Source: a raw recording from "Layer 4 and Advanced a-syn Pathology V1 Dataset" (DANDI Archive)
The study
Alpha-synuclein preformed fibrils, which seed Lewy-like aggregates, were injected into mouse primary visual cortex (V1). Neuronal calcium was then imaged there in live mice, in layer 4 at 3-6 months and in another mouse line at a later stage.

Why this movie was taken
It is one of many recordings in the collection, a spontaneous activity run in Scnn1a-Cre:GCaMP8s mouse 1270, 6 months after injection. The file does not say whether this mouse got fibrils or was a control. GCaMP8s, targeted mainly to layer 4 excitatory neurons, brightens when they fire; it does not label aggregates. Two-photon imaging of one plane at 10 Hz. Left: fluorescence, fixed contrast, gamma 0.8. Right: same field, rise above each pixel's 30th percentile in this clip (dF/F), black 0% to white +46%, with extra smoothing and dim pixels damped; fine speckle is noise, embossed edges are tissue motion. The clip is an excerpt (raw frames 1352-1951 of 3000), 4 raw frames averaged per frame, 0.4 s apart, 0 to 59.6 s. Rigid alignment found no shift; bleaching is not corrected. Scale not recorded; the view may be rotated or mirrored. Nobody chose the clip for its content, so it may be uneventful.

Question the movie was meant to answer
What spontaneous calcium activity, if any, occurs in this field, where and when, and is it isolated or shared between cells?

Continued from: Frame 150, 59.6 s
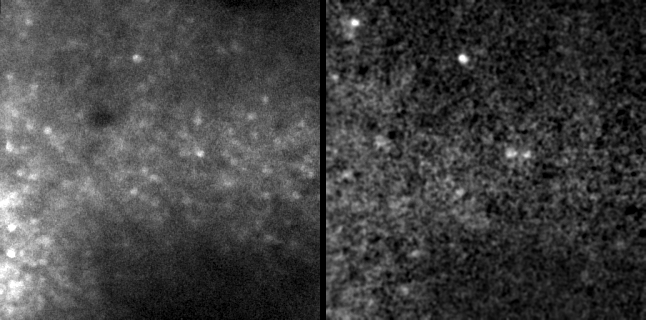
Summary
Layer 4 excitatory neurons receive thalamic input, excite one another and are restrained by local inhibition. Spikes admit calcium, so GCaMP8s brightens briefly in cells that have just fired. Over this minute about 43 of some 234 detectable cell bodies showed a clear transient, mostly short, for example one neuron at 0.0-0.8 s and another at 28.8 s, when the surrounding haze was almost absent. A vessel-side cell stayed active much longer, from about 38.8 to 47.6 s with a weaker spell at 42.8-44.0 s, probably by repeated spiking.

Superimposed were diffuse rises between the somata, first at 4.0 s and strongest near 20.0 s (about 23%) and 45.6 s (about 27%), with a train of others from 38.0 s to the end. They lasted from 0.4 s to a few seconds. Common thalamic or recurrent drive to axons and dendrites could produce them; strong neuropil signal is known for this sensor family (PMC10060165), and in layer 2/3 of V1 neuropil is far more coherent across space than cells are (PMC5519560). Resting somata did not blur as the haze rose, and gained only about a third of the contrast that a general brightening would give, so neither defocus nor illumination alone explains it. Small movements did occur, notably at the two largest rises and as a slow creep late in the clip, and may add to some abrupt changes.

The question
The movie answers most of it. Spontaneous activity does occur: compact soma-sized transients recur across the field, except within the dimmest cortex, where detection is poor. Isolated firing is well supported, especially at 0.4-0.8 and 28.8 s. Activity is also partly shared: the number of active cells rises with the haze, from about 0.3 at a time when it is absent to about two when it exceeds 8% and four when it exceeds 15%. The densest overlap is at 44.8-46.0 s, with up to seven cells, often with staggered starts. Even then most cells stay flat, so network-wide synchronous firing is not shown. Treatment is unknown and aggregates are unlabelled, so nothing here can be attributed to alpha-synuclein.

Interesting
First, diffuse rises recur every few seconds and cells fire preferentially during them. Similar field-wide fluctuations appear in another run of this mouse and in another mouse, so they are not peculiar to this field. Arousal or locomotion could drive neuropil activity and move the tissue together. I am confident they recur and fairly confident much of the signal is neural. Recording running, pupil and a calcium-insensitive structural marker would separate the rest.

Second, the vessel-side cell kept firing for about nine seconds, through both the shared rises and the gaps between them. It could be unusually excitable, or simply more strongly driven in a normal active state. Sustained high calcium is likely; abnormality is a guess. In another fibril model and cortical area, spontaneous activity and synchrony were increased (PMC8643497). Following this cell across sessions and comparing fibril and control mice would test it.

Third, a soma at the same place far from the dim cortex is active at both 38.0-38.4 and 59.6 s, each time with different companions. Common drive may recruit shifting subsets rather than a fixed ensemble. Confidence is low after so few events. Segmenting cells over the full recording and comparing co-activity with time-shuffled data would test it.

